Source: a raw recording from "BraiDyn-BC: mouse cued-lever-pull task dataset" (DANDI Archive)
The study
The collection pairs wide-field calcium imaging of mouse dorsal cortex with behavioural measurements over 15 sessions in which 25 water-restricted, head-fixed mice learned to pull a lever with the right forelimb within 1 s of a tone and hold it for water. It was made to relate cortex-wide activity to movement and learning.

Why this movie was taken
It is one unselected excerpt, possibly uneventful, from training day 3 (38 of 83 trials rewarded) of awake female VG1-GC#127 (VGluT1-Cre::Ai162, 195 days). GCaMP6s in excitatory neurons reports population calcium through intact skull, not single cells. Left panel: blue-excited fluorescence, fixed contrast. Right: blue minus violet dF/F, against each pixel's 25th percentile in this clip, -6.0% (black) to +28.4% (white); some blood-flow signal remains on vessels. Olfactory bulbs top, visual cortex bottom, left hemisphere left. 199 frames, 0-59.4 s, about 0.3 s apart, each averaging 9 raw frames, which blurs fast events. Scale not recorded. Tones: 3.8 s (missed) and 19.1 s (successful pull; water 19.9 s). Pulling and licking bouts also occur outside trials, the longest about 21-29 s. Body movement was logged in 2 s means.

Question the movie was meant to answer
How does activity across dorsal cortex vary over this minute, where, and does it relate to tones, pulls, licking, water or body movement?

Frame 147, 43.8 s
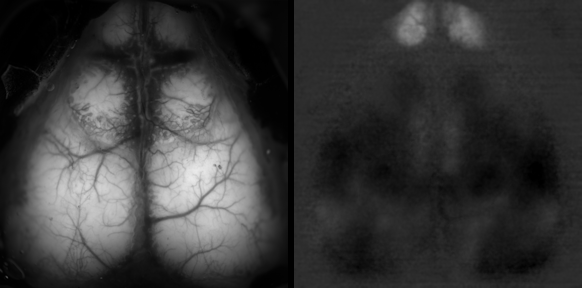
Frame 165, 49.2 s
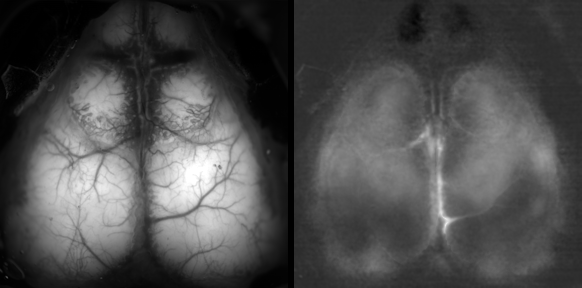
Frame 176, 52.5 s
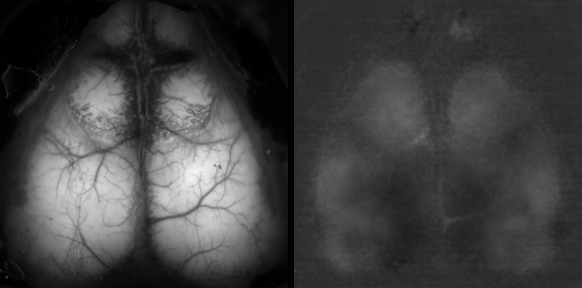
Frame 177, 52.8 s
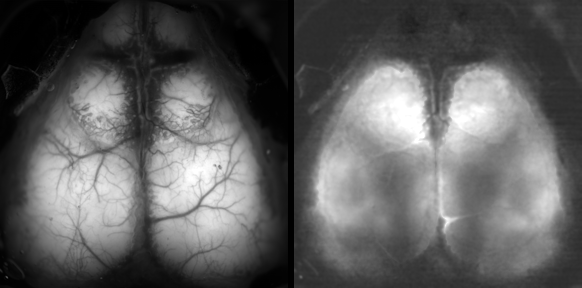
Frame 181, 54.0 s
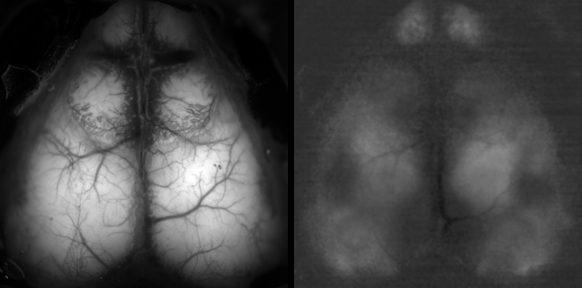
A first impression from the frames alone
Pull-related foci invert into compact local low points between bouts. Sites active during pulls become discrete dark cores at 40.5, 44.1 and 59.4 s, deeper than neighbouring cortex. On the right, the dark core lies where the compact 11.1 s hot spot lay and is smaller than the extended focus seen at 16.8 or 25.2 s. Simple calcium decay would return to baseline without making a selective trough. Local inhibition, lost thalamic drive, afterhyperpolarization or local blood signal could do it.

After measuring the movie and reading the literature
Pull-active cortex spots look dark during some pauses
Two cortex spots that brighten when the mouse pulls a lever look darker than their neighbours in 5 of 13 pauses, but many other places do this as strongly, so it is best read as ordinary quiet, exaggerated by the display's zero line and blood correction.

First, what cannot be tested here: the cause. There is no interneuron, spiking or raw violet recording, and one minute is too short for release-aligned statistics.

Seen: two medial somatosensory spots brighten with pulling and, in some pauses, look darker than their surroundings. At 40.5, 44.1 and 59.4 s cores read -3.3 to -6.0% while rings read -1.4 to -2.6%, against 0.06% background fluctuation. The inversion occurs in 5 of 13 pauses on each side, so 8 of 13 lack it, and it is also present at 3.6-5.4 s, before any logged pull or lick of the clip. The right dark core sits near the 11.1 s hot spot and is smaller than the extended focus at 44.1 and 59.4 s, not clearly at 40.2-40.5 s.

Processing contributes. The display's zero is each pixel's 25th percentile in this clip, which at a frequently active site lies far above its quiet floor: 5.1% at the cores, 3.3% in the ring. Re-zeroing to the 5th percentile shrinks the contrast from about -2.9 to about -1.1%. Violet moves opposite to blue, so plain subtraction enlarges it further. Nine-frame averaging cannot create it; the short excerpt can, through the zero.

Processing is not everything. Blue alone dips, and in blue re-zeroing barely changes the main movie (-1.7 to -1.9, -2.2 to -1.8). Across all 12 foci re-zeroing removes half or more in only 5, and deepens one. So neighbours do remain a little more active while the core is near its floor.

Is this special to pull sites? Not clearly. Of 173 grid sites 18% have a deeper low-tail contrast than the pull foci, and 69-71% after re-zeroing; visual patches are as dark in the same frames. A pull-driven undershoot should follow pulls and scale with them: before and after minima agree (lower after in 7 of 12 bouts) and bout size does not matter. Against my reading, blue cores are about 2% lower after bouts than before in two other movies, core-specifically in one, rec_16130957. Regressing violet out removes the right contrast and reduces the left, but that fit is unreliable with a lagging blood signal.

Some inversion is found in 5 of 5 other movies, clean compact cores in 1 by eye.

The nearest opened paper, PMC9671502, describes a negative calcium phase before lever pulls and large slow limb-cortex swings; only the compact single-pause shape is left. I found no account of it in the source passages read. Best reading, inferred: ordinary quiet at a highly variable site.

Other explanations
1. Selective active suppression, lost drive or afterhyperpolarization after a pull (about 12%). For: blue itself dips; residual contrast at the 5th-percentile zero in 11 of 12 foci (-0.6 to -2.8%); among the most variable sites the foci are fairly low in several movies (e.g. 2-7% deeper, rec_16131045, 25th percentile); blue cores about 2% lower after bouts than before in rec_16130820 and rec_16130957, with a core-specific part (-1.7%) only in rec_16130957. Against: present before any logged pull, absent in 8 of 13 pauses, no dependence on bout size in the main movie, similar contrast elsewhere. Decisive tests (interneuron imaging, laminar spiking, many-trial release-aligned averages) cannot be run here.
2. Blood signal or correction as sole cause (about 10%; a contributor for certain in the displayed number). For: violet term enlarges contrast; blue and violet anticorrelate with violet lagging 0.6-1.2 s (r to -0.76); regressing violet out per ROI cuts inverted contrast from -3.0 to -0.9 left and -2.4 to +0.1 right, so the reader's refutation test came out against it on the right. Against: blue alone inverts; zero-lag regression in 60 s mixes the delayed blood response to activity (right slope negative), so not decisive.
3. Simple calcium decay: compatible. The claim that decay cannot make a trough assumes zero is rest; it is a percentile of a frequently active clip.
4. Noise, motion or saturation alone (about 2%): bilateral, repeated; clipping hits 1-3% of core pixel samples in main, but makes frames 135-137 left depth a lower bound.

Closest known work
Nearest: PMC9671502 (opened, keyword passages), mouse widefield calcium in a self-initiated lever-pull task. Same: negative calcium phase in motor cortex from about 5 s before pulls; large slow swings in limb cortex, whose activity best predicts pulls. Differs: trial-averaged atlas areas, before pulls, no core-surround measure. Left as new: only the compact shape in single pauses, a descriptive detail.
PMC10120783 (opened): activity falls below rest during and after motorized treadmill stopping, broad, not in spontaneous stopping.
PMC7815594 (opened): tonic activity raises fluorescence baseline, so its interruption reads negative; zebrafish, cellular.
PMC12119086 (opened): blood occlusion gives spatially varied, behaviour-linked change in calcium-independent GFP.
PMC8032960 (abstract only): F0 method strongly affects interpretation.

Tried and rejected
Noise, clipping, motion as sole cause. Pure violet origin (blue inverts). Pull-scaled undershoot in main. My first draft leaned on the raised zero as the main cause; the 12-site test narrowed that to a contributor. Regression correction: tried, degenerate over 60 s because violet lags. Core location comes from activity maps, no atlas, so 'hindlimb/trunk' is unverified. Searches found no report of the same troughs, title/abstract matches only. Blue was rebuilt from 8-bit gamma-coded frames; violet inherits clipping error. The inversion threshold (1.5%) was chosen after seeing the data, and frames are autocorrelated, so no p-value is given.

